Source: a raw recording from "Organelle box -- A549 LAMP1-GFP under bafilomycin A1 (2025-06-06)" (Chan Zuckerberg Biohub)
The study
Live, uninfected A549 human lung adenocarcinoma cells, endogenously GFP-tagged at LAMP1 (a marker for lysosomes), were given bafilomycin A1 (5 or 50 nM), which blocks lysosomal acidification, or the vehicle DMSO, and imaged four times on a spinning-disk confocal, starting about 3 h or 20 h after treatment. Nine fields were filmed per condition.

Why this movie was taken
It is one field of well 01, a vehicle control (DMSO, no bafilomycin) given 20 h before the first frame. Top left: LAMP1-GFP. Top right: brightfield, one plane. Bottom left: nuclear stain. Bottom right: merge, GFP green and nuclear stain magenta. There are only 4 frames, at 20, 21.65, 22.65 and 23.65 h after treatment; cells can move, divide or detach unseen between them. Scale 0.349 µm per pixel. GFP is a maximum projection that may not span the cells' whole depth. Fluorescence is reduced in size and shown with gamma 0.7 at fixed contrast; the brightest parts can saturate. Bleaching, drift and focus are uncorrected. Fields of one well may overlap and are not independent replicates. The field was not chosen for what it shows.

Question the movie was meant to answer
Under vehicle alone, what are the distribution and brightness of LAMP1-GFP, the cells' shape and the nuclei like, and does any of these change across the four frames?

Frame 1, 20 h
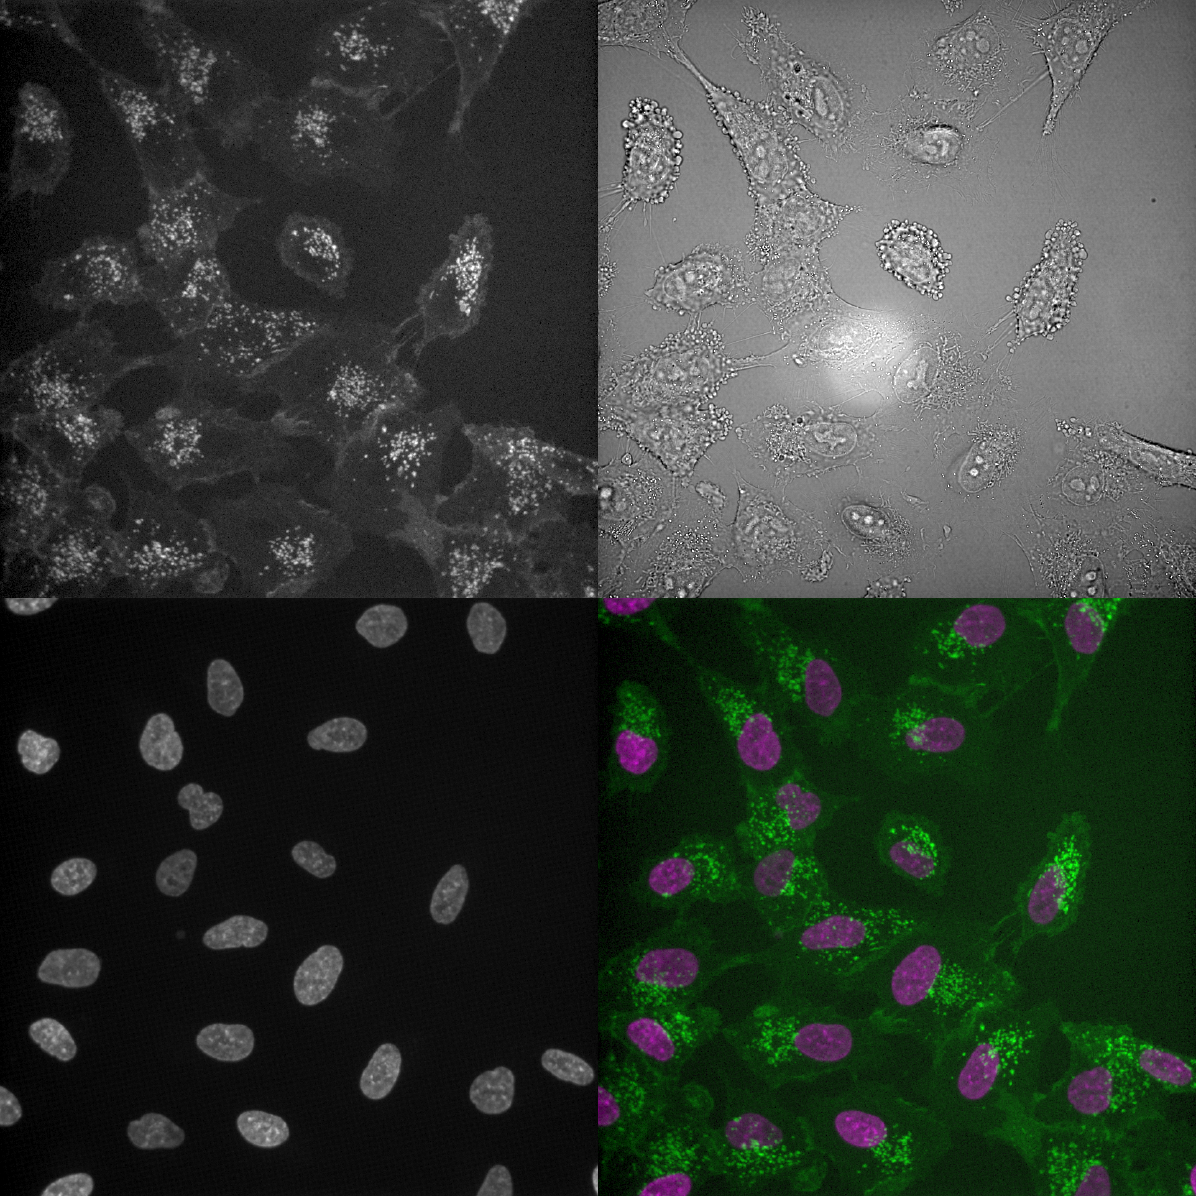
These A549 lung carcinoma cells keep their degradative compartment running in vehicle alone, giving the baseline against which bafilomycin is to be judged. LAMP1 is a heavily glycosylated protein of the late endosome and lysosome membrane, so its GFP tag reports where those organelles are, but not their pH or enzyme activity. Normally the V-ATPase pumps protons into the lumen to activate hydrolases, while dynein draws lysosomes toward the microtubule-organizing centre and kinesins carry them outward. Bafilomycin blocks the pump; DMSO should not.

At 20 h, most cells hold many small, separate LAMP1 puncta gathered on one side of the nucleus, as expected if inward transport dominates, probably around the centrosome. One cell in the central group has its puncta scattered more widely. Faint LAMP1 across cell bodies and along edges probably includes plasma membrane and biosynthetic pools.

The nuclei are mostly smooth ovals with speckled chromatin, one is clearly lobed, and none shows mitotic condensation or apoptotic fragmentation. Many cells are spread and joined by thin processes, but several, especially isolated ones, are compact and rimmed with rounded, bleb-like protrusions. Since no bafilomycin is present, this may reflect handling or imaging stress, or weak adhesion; the frame cannot say which.

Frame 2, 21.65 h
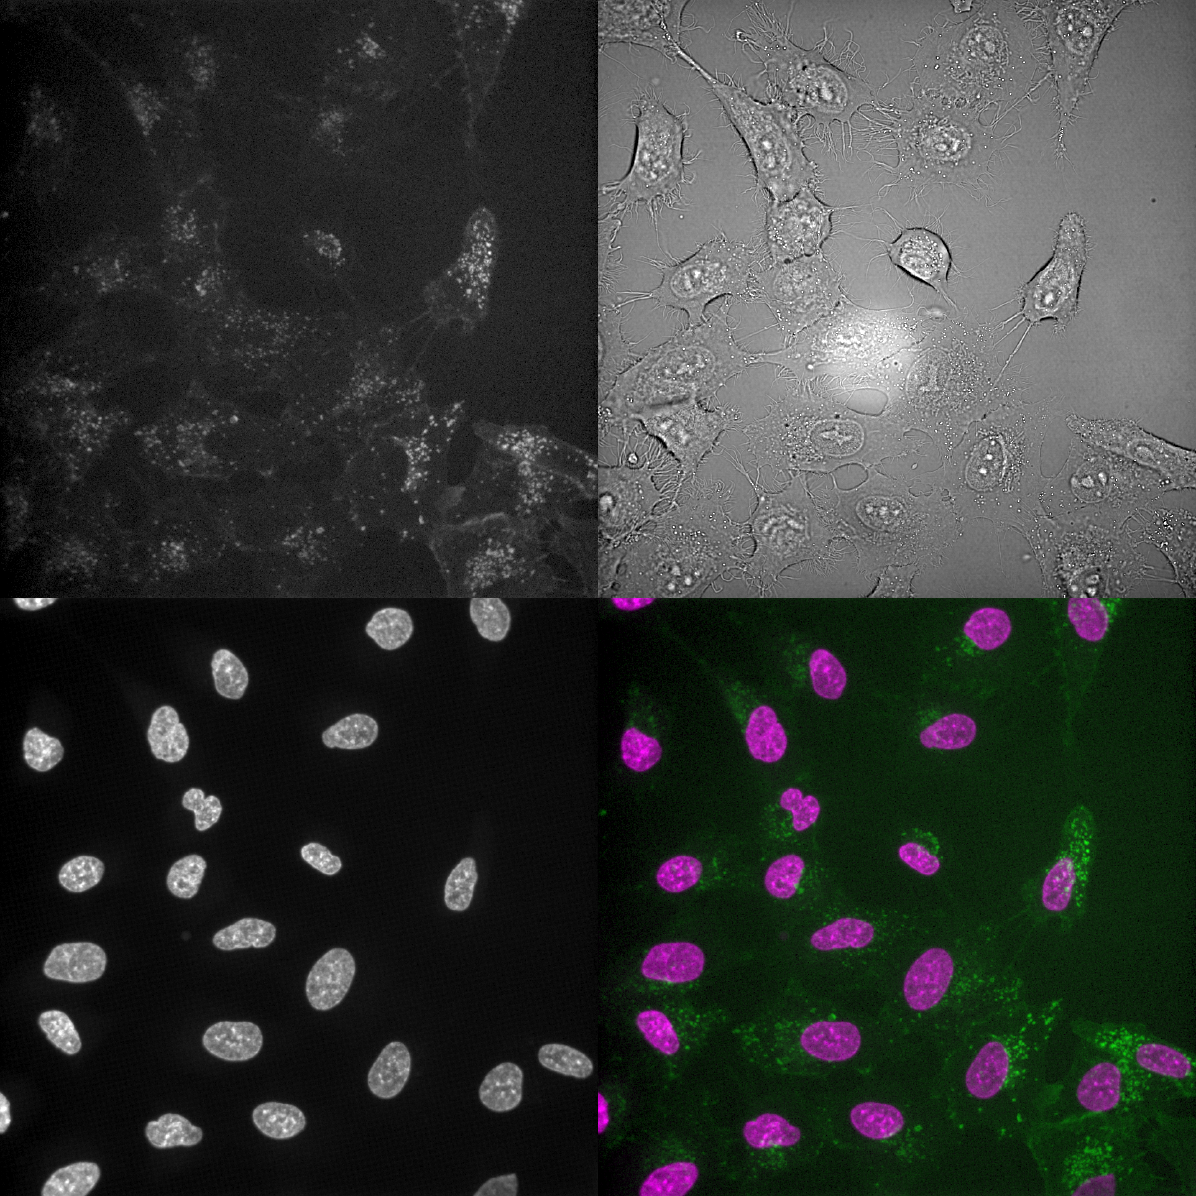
The cells have stopped blebbing, probably by rebuilding the actin cortex beneath the detached membrane; blebs normally retract within a minute or two once that cortex re-forms (PMC4632591). The bead-like protrusions are mostly gone, leaving smoother edges fringed with fine processes, some spanning gaps between neighbours: retraction fibres of margins that have pulled back, or filopodia. One isolated cell has rounded further, but most stay spread. The frame cannot say whether the stress is over.

LAMP1-GFP has dimmed in every cell, but unevenly. Puncta keep about 40% of their brightness in the upper-left part of the field, which a neighbouring field also imaged, and about 70-80% in the elongated isolated cell and the lower-right group. LAMP1 is normally long-lived, so widespread degradation in 1.65 h is unlikely; bleaching from repeated exposure explains the pattern best, with focus as a possible contributor. The lysosomes remain discrete. They stay clustered beside the nucleus in most upper cells, but several cells in the lower half now have looser, outward-reaching clusters, consistent with kinesin-driven transport or a change in cell shape.

Nuclear stain has roughly doubled while nuclear area barely changed, so continued dye uptake is likelier than better focus. The lobed nucleus is more deeply indented, but no nucleus shows mitosis or apoptotic fragmentation.

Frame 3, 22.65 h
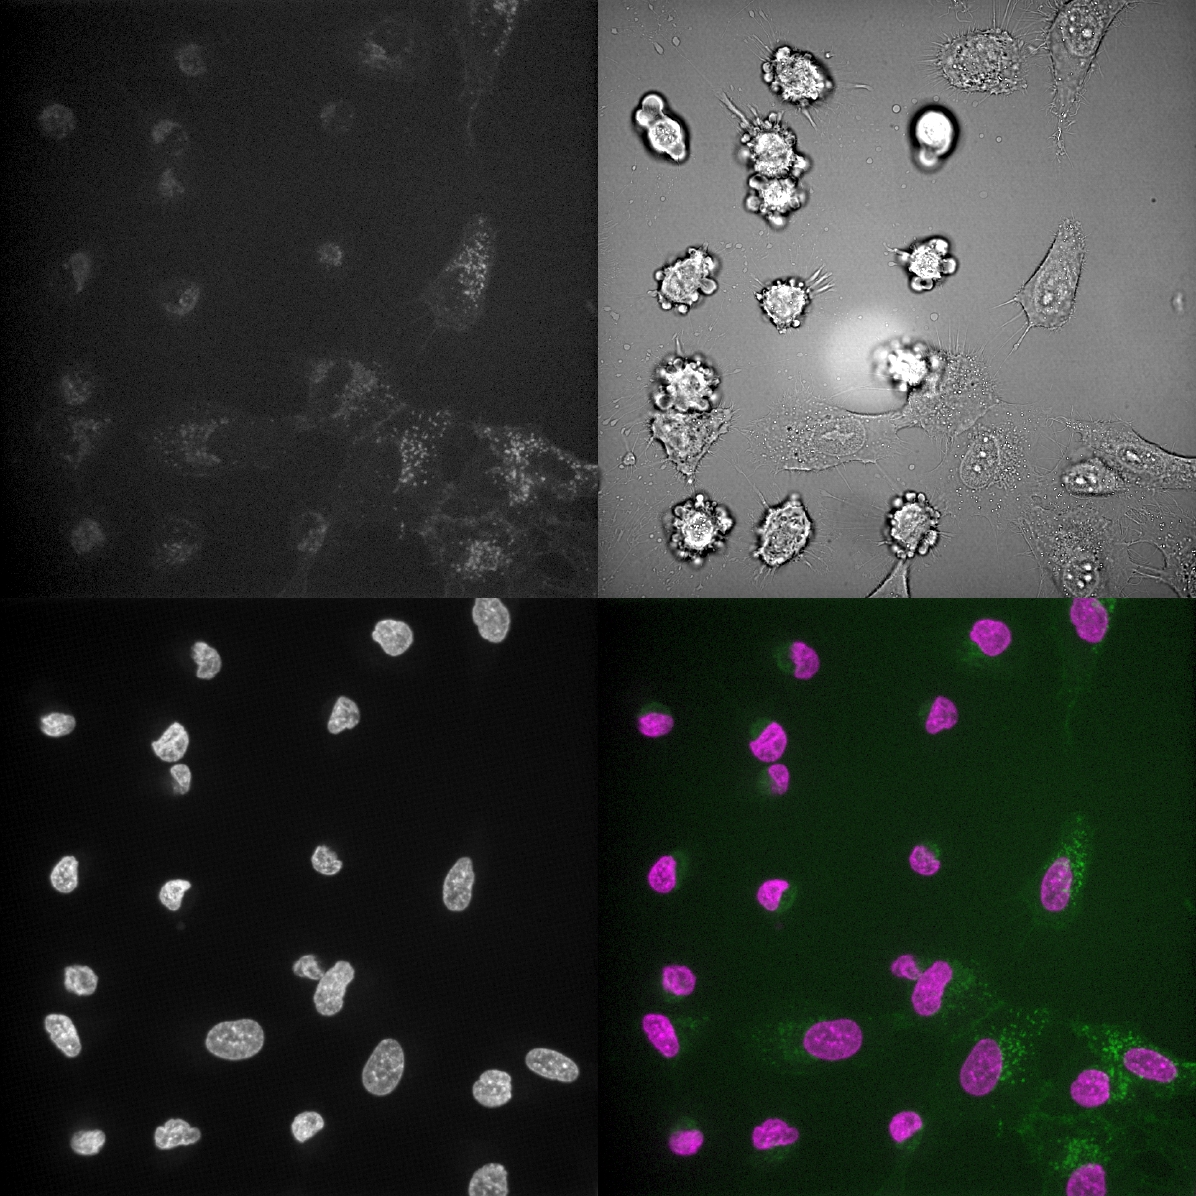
More than half the cells (13 of 23), across the left, the upper middle and the bottom of the field, have lost their spread shape, pulling into refractile balls covered with blebs, some trailing stiff retraction fibres. Strong actomyosin contraction on failing adhesions would do this, as pressure pushes membrane off the cortex. It is not mitotic rounding: their nuclei have about half the projected area of spread ones and are kidney-shaped or folded, without condensed chromosomes. No nucleus has fragmented, so early apoptosis is possible but unproven.

In rounded cells, LAMP1 has collapsed into a dim, blurred patch, often within the nuclear indentation, probably because lysosomes are crowded into less cytoplasm and lie partly outside the focal range.

The elongated cell, the top-right cell and the lower-right group, which had bleached least, remain spread. Eight of nine cells in the part of the field that was also imaged from a neighbouring field have rounded, against five of fourteen elsewhere. That match suggests light damage; excited fluorophores make reactive oxygen species that can injure membranes and mitochondria (PMC11567556). The fit is imperfect: two dim cells, one flat and one central, still hold on. The disappearance of blebs an hour earlier was therefore only a lull.

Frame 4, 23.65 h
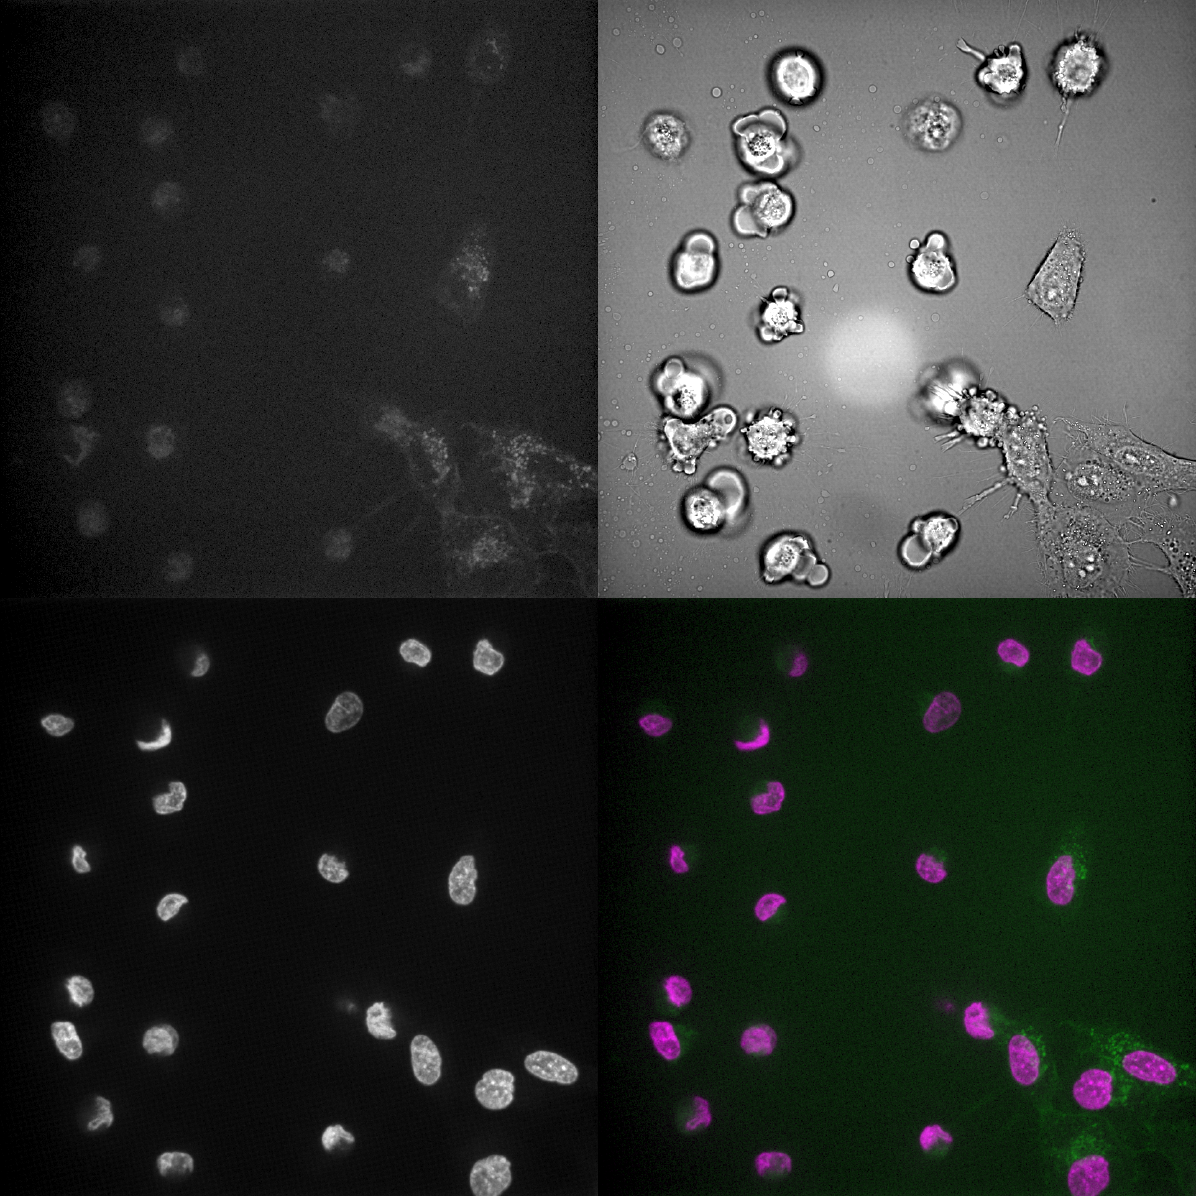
The failure of adhesion is spreading, now to 18 of 23 cells, and cells that collapsed earlier seem to be losing control of volume. The flat dim cell has balled up, strengthening the link between bleaching and collapse. Yet the top-right cell, which had kept much of its LAMP1 signal, has rounded too, as has its upper neighbour, so weaker bleaching does not guarantee escape. A central-group cell is blebbing and its lower-right neighbour is retracting onto stout fibres, while the rounded cell beside them has lifted out of focus as its attachment fails.

Many earlier-rounded cells have swapped numerous small blebs for a few large, clear ones, probably because the cortex no longer re-forms to pull them back. Two have lost their refractile look. One of these has a paler nucleus that has re-expanded since the previous frame but is still smaller than when spread, suggesting swelling and leakage; other rounded nuclei also fade as they leave the focal plane, so pallor alone is weak evidence. One nucleus is a thin, bright crescent, squeezed or condensed, but none has visibly fragmented. This leans toward lytic injury, though without a death marker apoptosis ending in lysis remains possible.

LAMP1 puncta persist mainly in the lower-right group and the isolated cell, but dimmer. These later frames are therefore not a healthy vehicle baseline.

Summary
LAMP1 sits in the membrane of late endosomes and lysosomes, which motors normally draw toward the nucleus or carry outward. At 20 h, under vehicle alone, most cells held many separate, bright, juxtanuclear puncta beside smooth interphase nuclei, though several cells were already blebbing. By 21.65 h the blebs had mostly gone and fine processes had appeared, probably as the cortex re-formed, while LAMP1-GFP had dimmed everywhere, least in the elongated cell and near the lower right, and puncta had spread outward in several lower cells. By 22.65 h 13 of 23 cells, on the left and along the top and bottom, had contracted into blebbing balls, with folded nuclei and LAMP1 reduced to dim patches. By 23.65 h 18 had collapsed. Large clear blebs and one pale, re-expanded nucleus suggest lost volume control. Four cells in the lower-right group, one of them retracting, and the elongated cell, though shortened, were not yet rounded. Light damage is the likeliest cause, but it is not proven here.

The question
The movie answers partly. The 20 h frame is the best baseline: LAMP1-GFP is bright, punctate and juxtanuclear, with fainter cell-body and edge signal; nuclei are mostly smooth ovals and many cells are spread, although blebbing means even this frame is not stress-free. All three features then change. LAMP1-GFP falls at 21.65 h, before most cells round. Nuclear stain doubles by then, probably by dye uptake. Cell shape fails at 22.65 and 23.65 h, when nuclei shrink, fold or, in one case, re-expand. The GFP loss cannot be read as less LAMP1, because bleaching, focus and rounding contribute. Nor can the collapse be assigned to DMSO: two other fields of this well also collapse, but one DMSO field imaged from 3 h shows only limited rounding, and one 50 nM bafilomycin field at 20 h stays mostly spread. Those fields differ in density or treatment time, and there is no unimaged comparison. The signal does not measure acidity.

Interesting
1. Cells that had rounded by 22.65 h had kept a median of about 43% of their puncta brightness at 21.65 h, the others about 68%. A neighbouring field overlaps the upper-left two fifths of this one, where eight of nine cells had rounded, against five of fourteen elsewhere. Both may record light dose, with the nuclear dye as a possible sensitizer. Moderately sure; other overlaps are unmapped. Map the exposures, vary dose, omit the dye and include unimaged wells.

2. Rounded cells often have kidney-shaped nuclei with the LAMP1 patch in the hollow. Contraction may press the nucleus around a centrosome and lysosome cluster. The association is fairly clear, the mechanism a guess; one nucleus was lobed from the start. Label centrosomes and lamin, and compare blebbistatin and nocodazole.

3. Small blebs give way to large clear ones, and one smooth, rounded cell later has a bigger, paler nucleus, without visible fragmentation anywhere. This could be lytic injury in which the cortex no longer retracts blebs. Low to moderate confidence: late apoptosis with lysis remains possible. Image propidium iodide, annexin V, a caspase reporter and F-actin every few minutes at low light.

